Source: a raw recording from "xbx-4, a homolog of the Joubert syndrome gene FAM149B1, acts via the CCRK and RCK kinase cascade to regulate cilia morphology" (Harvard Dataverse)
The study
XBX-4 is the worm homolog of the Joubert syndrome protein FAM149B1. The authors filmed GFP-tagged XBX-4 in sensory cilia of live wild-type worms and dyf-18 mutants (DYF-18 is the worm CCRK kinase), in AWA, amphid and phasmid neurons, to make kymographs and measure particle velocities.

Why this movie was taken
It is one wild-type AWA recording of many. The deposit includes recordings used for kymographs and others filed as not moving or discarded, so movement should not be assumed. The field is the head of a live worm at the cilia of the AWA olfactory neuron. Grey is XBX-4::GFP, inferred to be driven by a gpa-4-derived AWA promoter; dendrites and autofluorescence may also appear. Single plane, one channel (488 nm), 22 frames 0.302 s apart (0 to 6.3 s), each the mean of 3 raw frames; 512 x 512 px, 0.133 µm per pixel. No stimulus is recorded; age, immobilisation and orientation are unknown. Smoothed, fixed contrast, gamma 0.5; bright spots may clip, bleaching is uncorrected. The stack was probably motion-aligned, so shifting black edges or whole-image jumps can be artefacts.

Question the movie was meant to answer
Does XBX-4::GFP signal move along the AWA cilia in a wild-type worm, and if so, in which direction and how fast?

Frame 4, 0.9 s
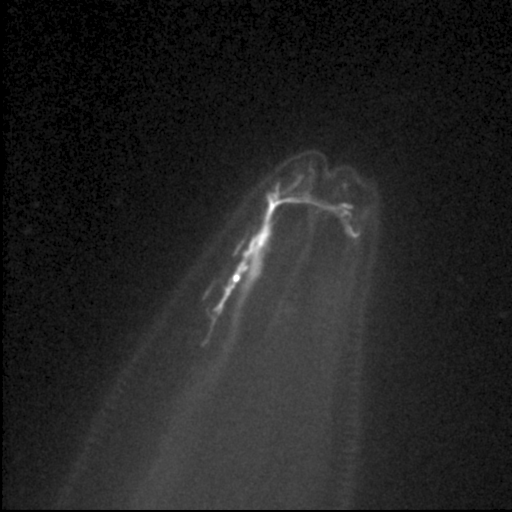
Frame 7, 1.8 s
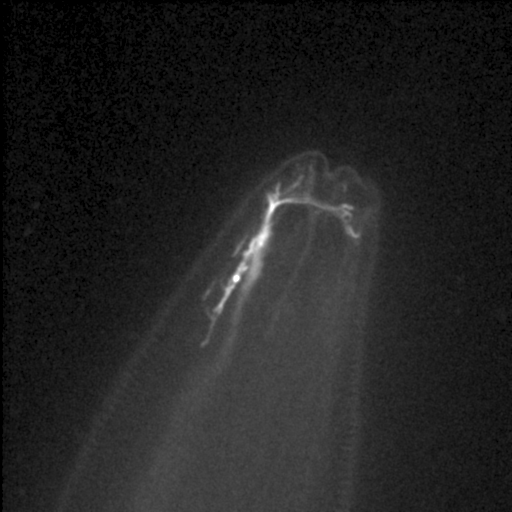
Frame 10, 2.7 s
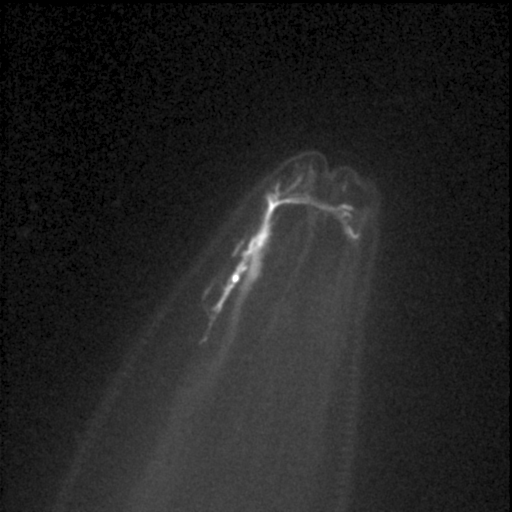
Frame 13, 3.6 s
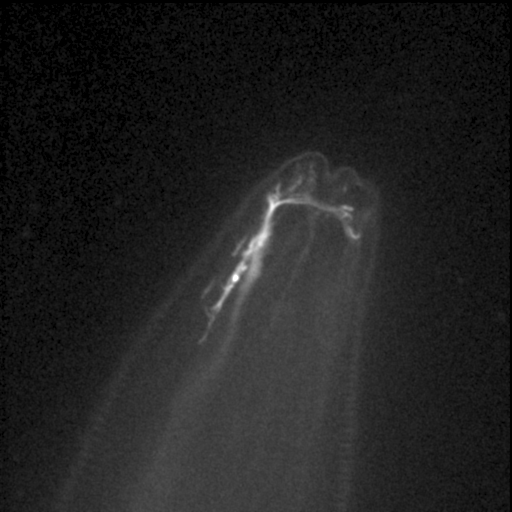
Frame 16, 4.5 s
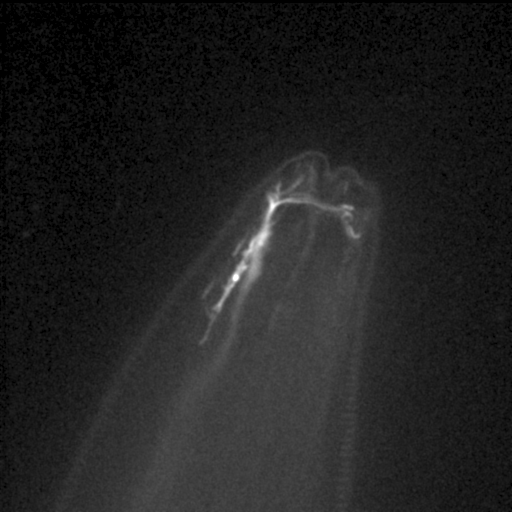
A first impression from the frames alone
A small fraction of XBX-4 appears to travel forward through a fixed pool in the stalk. By the measurements in the notes, XBX-4-rich and XBX-4-poor stretches only 2-4% from the local signal reach points nearer the fork with growing delay, at about 0.8-0.95 µm/s. Both halves of the stalk width show this and the neighbouring tissue does not. The contact sheets show only a steady stalk, so the evidence rests on subtracting the steady signal. The speed falls in the range known for kinesin-driven anterograde IFT, so XBX-4 is probably an occasional or low-stoichiometry IFT passenger. The low contrast would be expected if most stalk XBX-4 is bound or diffusing. A focus ripple or a chance pattern in noise remains possible because the effect is weak and several branches were tested.

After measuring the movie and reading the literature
Faint tipward XBX-4 drift in one AWA stalk
In one wild-type worm, faint ripples of the ciliary protein XBX-4 travel toward the tip of a smell neuron's cilium at about 0.8 µm per second, a speed typical of ciliary transport, but two of three other normal recordings did not show it and the motor responsible was not tested.

What could not be tested comes first. No IFT co-marker or motor mutant was available, so the carrier of this signal is inferred. Replication goes against generality: the drift is clear in 1 of 4 wild-type AWA movies (this one), weak in one, absent in two.

The recording shows XBX-4::GFP in the cilium of an AWA olfactory neuron. By eye the stalk is steady. The first reader proposed that a few percent of the signal travels through that fixed pool toward the tip.

I undid the display gamma, followed a 5.3 µm line along the stalk and removed the average profile, bleaching and the patterns that sideways motion and defocus would produce. A 1-3% fluctuation remains, strongest in the distal half, correlated along +0.8 µm/s (r=0.20-0.22) and not along the opposite slope. Registration, exact path, filtering or dropping any one frame do not change the speed. None of 200 frame shuffles matched it; direction-symmetric surrogates gave p=0.005 for direction and 0.03 for strength. None of 250 random tissue lines and none of 60 simulated shift, rotation or focus-tilt series reached it. Synthetic 3% particles give a similar score.

Several measurements weaken the account. Frames 1-11 carry most of the signal, the reader's frames 5-16 are marginal and frames 12-22 alone are not significant. The right half of the stalk fails the surrogate test. Lines 10-16 px away reach 0.06-0.09. A bright lip process shows a directional residual of opposite sign (r=0.18). In movie 072 the tipward bias near 0.6 µm/s fails some nulls, is confined to part of the window and hardly exceeds an off-cilium line. Movies 091 and 077 show none, although 3% particles would have raised their scores. The dyf-18 movies opened were too insensitive or too mobile to be controls.

Averaging three raw frames blurs motion but is direction-neutral. The authors' alignment cannot be undone here, and 6.3 s lets one brief event dominate.

The best explanation, about 60%, is that a small share of XBX-4 in this stalk is carried by anterograde intraflagellar transport while most is bound or diffusing. Speed, direction and place support it. The nearest paper I opened shows OSM-6 transport in the same AWA stalk (PMC11593760).

The biology is not new: the deposit states that the authors made kymographs of XBX-4::GFP movement in AWA cilia and quantified velocities. The paper could not be opened, so its numbers are not compared. This movie gives weak agreement with what the authors set out to measure.

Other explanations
(1) Motion, focus or tilt ripple along the tapering stalk: about 13%. For: the streaks are in the narrow distal half; a bright lip process shows a directional residual of the opposite sign (r=0.18). Against: 0 of 60 simulated shift, rotation or focus-tilt series reproduced it (largest directional difference 0.19 against 0.214), and motion projection leaves it. Non-rigid tissue waves were not simulated.
(2) Chance in a post hoc test: about 20%. For: surrogate p 0.005-0.03 on the data where it was found, several branches examined, 2 of 3 replicates negative. Against: 0 of 250 random tissue lines match it, although most of those lines are dimmer and noisier than a cilium.
(3) Directed transport not by IFT trains, such as membrane or vesicle flow: about 7%. Not separable here.
Processing: averaging three raw frames blurs 0.8 µm/s motion by about 1.8 px and hides faster motion, but it is direction-neutral and cannot by itself make a tipward slope; nor can fixed smoothing or gamma, which was undone. No consecutive frames are identical (difference 0.0040-0.0045). The authors' alignment could add interpolation ripple; unregistered and differently registered versions agree, but the unaligned raw stack was not available. Only 6.3 s was available, so one brief event weighs heavily.

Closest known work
Nearest paper opened: PMC11593760: OSM-6::split-GFP IFT in the AWA primary stalk, very rarely in thin branches. Same place and type of movement; different protein, and no AWA speed in the passages read. Left as new relative to it: only that XBX-4 shows such a drift, which the source deposit already measures.
PMC8692433 (source): tried, not openable. Same protein and cilium; AWA speeds and directions unread.
PMC11043347 (opened): single-molecule IFT motors and cargo in chemosensory cilia; kinesin-II velocity rises from about 0.1 to 0.35 µm/s across the transition zone and increases substantially beyond. Not XBX-4.
PMC9391949 (opened): XBX-4 regulates DYF-18; no XBX-4 movement in the passages read.
PMC13126320 (opened): behaviour of xbx-4 mutants; no XBX-4 transport in the passages read.
PMC10281263 (opened): interview that only mentions the gene.
PMC6482063 (Maurya 2019, CCRK/MAK in AWA): tried, not openable.

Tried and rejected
Transverse branch beyond the fork: a first scan showed anterograde signal rising toward 1.6 µm/s; with local registration it was about equal in both directions, rejected.
Apparent bidirectional streaks in wt_091 by eye: correlation 0.02, no better than surrogates, similar streaks off the cilium, rejected.
dyf-18 as negative control: inadequate sensitivity in 017, head motion in 022.
Late part of wt_072: no directional asymmetry, retrograde values slightly larger (0.09 against 0.04).
Motion, rotation and focus-tilt as the cause: simulated, not reproduced in 60 runs.
Checks returned no output and were rerun smaller.

